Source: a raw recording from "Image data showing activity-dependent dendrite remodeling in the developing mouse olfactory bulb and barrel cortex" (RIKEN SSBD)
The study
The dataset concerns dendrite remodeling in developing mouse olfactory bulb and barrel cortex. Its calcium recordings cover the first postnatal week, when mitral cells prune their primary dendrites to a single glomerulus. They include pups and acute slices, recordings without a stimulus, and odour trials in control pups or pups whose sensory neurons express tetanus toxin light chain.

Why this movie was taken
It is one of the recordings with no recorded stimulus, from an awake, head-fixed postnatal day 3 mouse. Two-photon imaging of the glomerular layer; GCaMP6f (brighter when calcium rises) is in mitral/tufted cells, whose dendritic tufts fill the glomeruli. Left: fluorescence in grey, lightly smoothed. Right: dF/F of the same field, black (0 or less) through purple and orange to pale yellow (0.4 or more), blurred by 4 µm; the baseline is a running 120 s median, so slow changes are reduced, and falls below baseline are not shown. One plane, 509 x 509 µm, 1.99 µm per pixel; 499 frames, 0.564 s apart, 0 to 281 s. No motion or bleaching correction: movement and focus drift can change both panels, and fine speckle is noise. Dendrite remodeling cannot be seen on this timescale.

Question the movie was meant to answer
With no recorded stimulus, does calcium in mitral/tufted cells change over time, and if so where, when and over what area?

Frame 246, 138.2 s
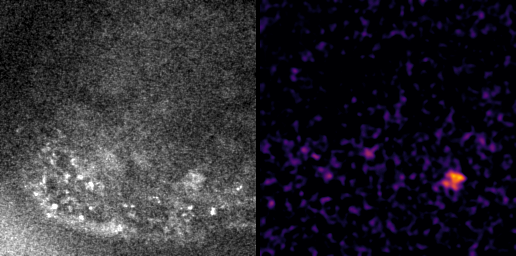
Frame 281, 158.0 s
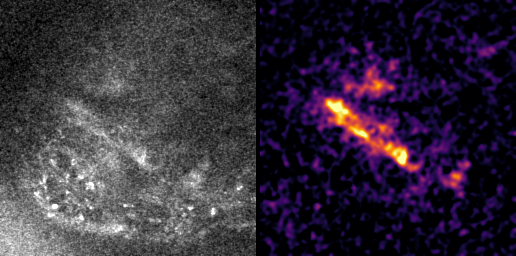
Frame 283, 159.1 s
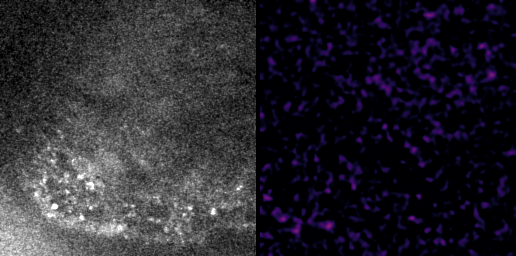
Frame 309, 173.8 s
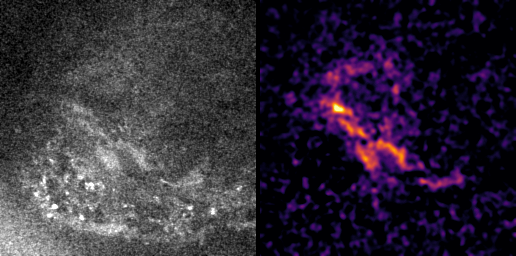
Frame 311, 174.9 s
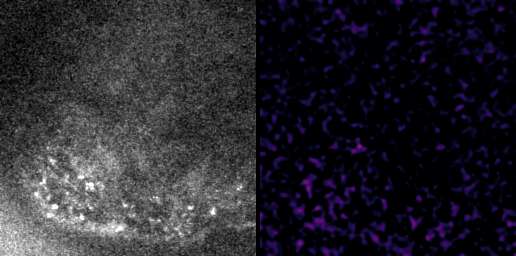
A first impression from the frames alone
Large joint bouts often follow a field-wide pause. Seen and noted: several of the widest or strongest bouts start from near-silence. Silence at 105.0-107.2 s precedes the 107.8-109.5 s sequence. Silence at 133.2-135.4 s precedes 136.0 s, and about 2 s of quiet precedes 206.0, 219.5 and 281.0 s. The frame before 158.0 s holds only a faint spot, and 262.4 s is almost silent before 262.9 s. In other developing networks, recovery from synaptic depression or refractoriness makes burst size depend on the preceding interval. Inference: a similar slow variable, such as vesicle recovery, afterhyperpolarisation or GABA tone, may set when many tufts can be recruited. That would explain apparent shared drive without an external trigger. The notes chose salient pauses, and intense events such as 165.9 s followed recent activity, so this is only a hypothesis.

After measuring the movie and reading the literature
Shared quiet gaps flank large glomerular bursts
In one newborn mouse's olfactory bulb, bursts shared between glomeruli are separated by shared quiet gaps of about 1-3 s; longer gaps weakly precede larger bursts, but a loose 3-4 s rhythm explains most of this and the recordings cannot show that a pause sets burst size.

Tests this claim needs but could not have: a second full-field pup, slices and drugs. All statements below concern nine territories in one plane of one P3 mouse; cause and mechanism are untested.

In the first postnatal week mitral and tufted cells fire without odour, and this patterned activity is thought to guide dendrite pruning. The first reader saw large shared bouts emerging from near-silence and proposed that a slow recovery process sets how many tufts join.

The silences are real for five of seven named bouts, which follow 4-5 quiet frames. One of these begins at a focus shift; 262.9 s was not preceded by silence, and 281.0 s followed the longest pause but recruited only two sites.

As a rule the link is weak. Twelve of 23 long pauses led to bouts of five or more sites, against 28 of 77 shorter ones (Fisher P 0.23), and 21 of 40 large bouts followed only one or two quiet frames. Preceding pause correlates with sites recruited at 0.11 to 0.36 depending on threshold. Corrected for thresholds it beats independently shifted traces (P 0.006), so the reader's stated refutation is not met; but against surrogates keeping the linear rhythm and coupling it is marginal (maximum P 0.074, mean 0.032), and it does not clearly exceed the relation with the following pause (P 0.11). Around 104 peaks of summed activity, larger peaks have less activity 1-2 s before (-0.34) and after (-0.37), which the phase surrogates reproduce.

The firmer finding is a loose 3-4 s rhythm with shared gaps. The dip at 1.7 s appears in three of three motion-free segments; 71 of 72 ordered pairs are negative, including pairs over 150 um apart, and 68 remain after removing background signal. The dip is equal forwards and backwards in time, and follows from synchrony plus each territory's own dip, so it does not show inhibition between glomeruli.

Could processing have made it? No frame averaging is stated for this movie, and changing the baseline hardly matters. Clipping and the 0.564 s interval blur single events. Aliased 1.5 or 2 Hz breathing is disfavoured by near-zero phase across scan rows, assuming the raster fills the frame time.

Other movies cannot settle it: the P6 strip shows mainly one glomerulus and no dip; the P4 axons show almost nothing but an intensity line. The nearest opened paper, PMC11873734, reports the patchwork activity and its bulb origin, without intervals or sizes in the passages read. Refractoriness and fatigue shaping bursts are known elsewhere. This is at most a new, single-animal case of a known kind.

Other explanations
1. Slow recovery variable (vesicles, AHP, GABA tone) setting burst size. For: preceding relation beats circular shifts after threshold correction (P 0.006) and is marginal against phase surrogates. Against: preceding does not significantly exceed following (P 0.11); rho 0.11-0.16 at z = 3, 4 and 8; large bouts usually follow short gaps; two of the longest pauses led to 1-2 sites. Mechanism untested. About 0.25.
2. Selection and event definition alone. For: independently shifted territories already give -0.17/-0.15. Against: observed effects and cross-territory dip exceed that null. About 0.08, though it contributes.
3. Sniff/heartbeat aliased by 0.564 s sampling. For: 1.5 or 2.04 Hz would fold to about 0.27 Hz. Against: rows 36-42 vs 90 differ by 27-35 deg, against 21-23 expected for 0.27 Hz and 114-175 for those aliases; assumes rows are the slow axis and the raster fills the frame; other alias frequencies were not tested. A review reports independence of sniffing. About 0.05.
4. Motion, focus, laser or scattered light. For: two real focus shifts; non-territory tissue correlates 0.31 with the activity. Against: shift windows excluded; image shifts correlate 0.07 or less and dark corners 0.17 or less; dip survives background regression and 150 um separation. About 0.02.

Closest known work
Nearest: PMC11873734 (opened): same circuit and patchwork activity, bulb origin; unpublished gabazine re-synchronisation of P6 slices. Left as new relative to what was read: the shared 1-2 s dip, the loose 3-4 s rhythm and the weak pause/size relation, in one movie.
PMC2098868 (opened, passages): retinal-wave model with activity-dependent refractory periods; same idea, intervals near 115 s, other tissue.
PMC3795681 (opened, passages): cortical cultures, facilitation plus two fatigue processes, adaptation 2-8 s; similar timescale, but in vitro with GABA-A blocked.
PMC4256014 (abstract only): slow afterhyperpolarisation sets retinal inter-wave interval.
PMC7244196 (abstract only): synchronous infra-slow oscillation of accessory bulb mitral cells; different structure and timescale.

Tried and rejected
Corrections to my first draft: the 1-99% null for the others' term is -0.045 to 0.042 (I had misread the printed table), and the dip is symmetric in time, so "one territory suppresses the others" is withdrawn.
One-frame gaps allowed in bouts: preceding rho 0.07, 0.11, 0.31, 0.21, 0.24, 0.06 at z = 3 to 8. Integrated dF/F: rho 0.06, 0.13, 0.34, 0.38 at z = 3 to 6, shift null returned NaN and unused. Baseline percentile 20 or 50 instead of 40: 70 and 71 of 72 pairs still negative. P4 0.22 Hz line as a repeat: rejected, since it is very narrow (about 25 times mean power) and of one sign over most of the field, probably an intensity artefact. Motion as the cause of P3 pauses: rejected.

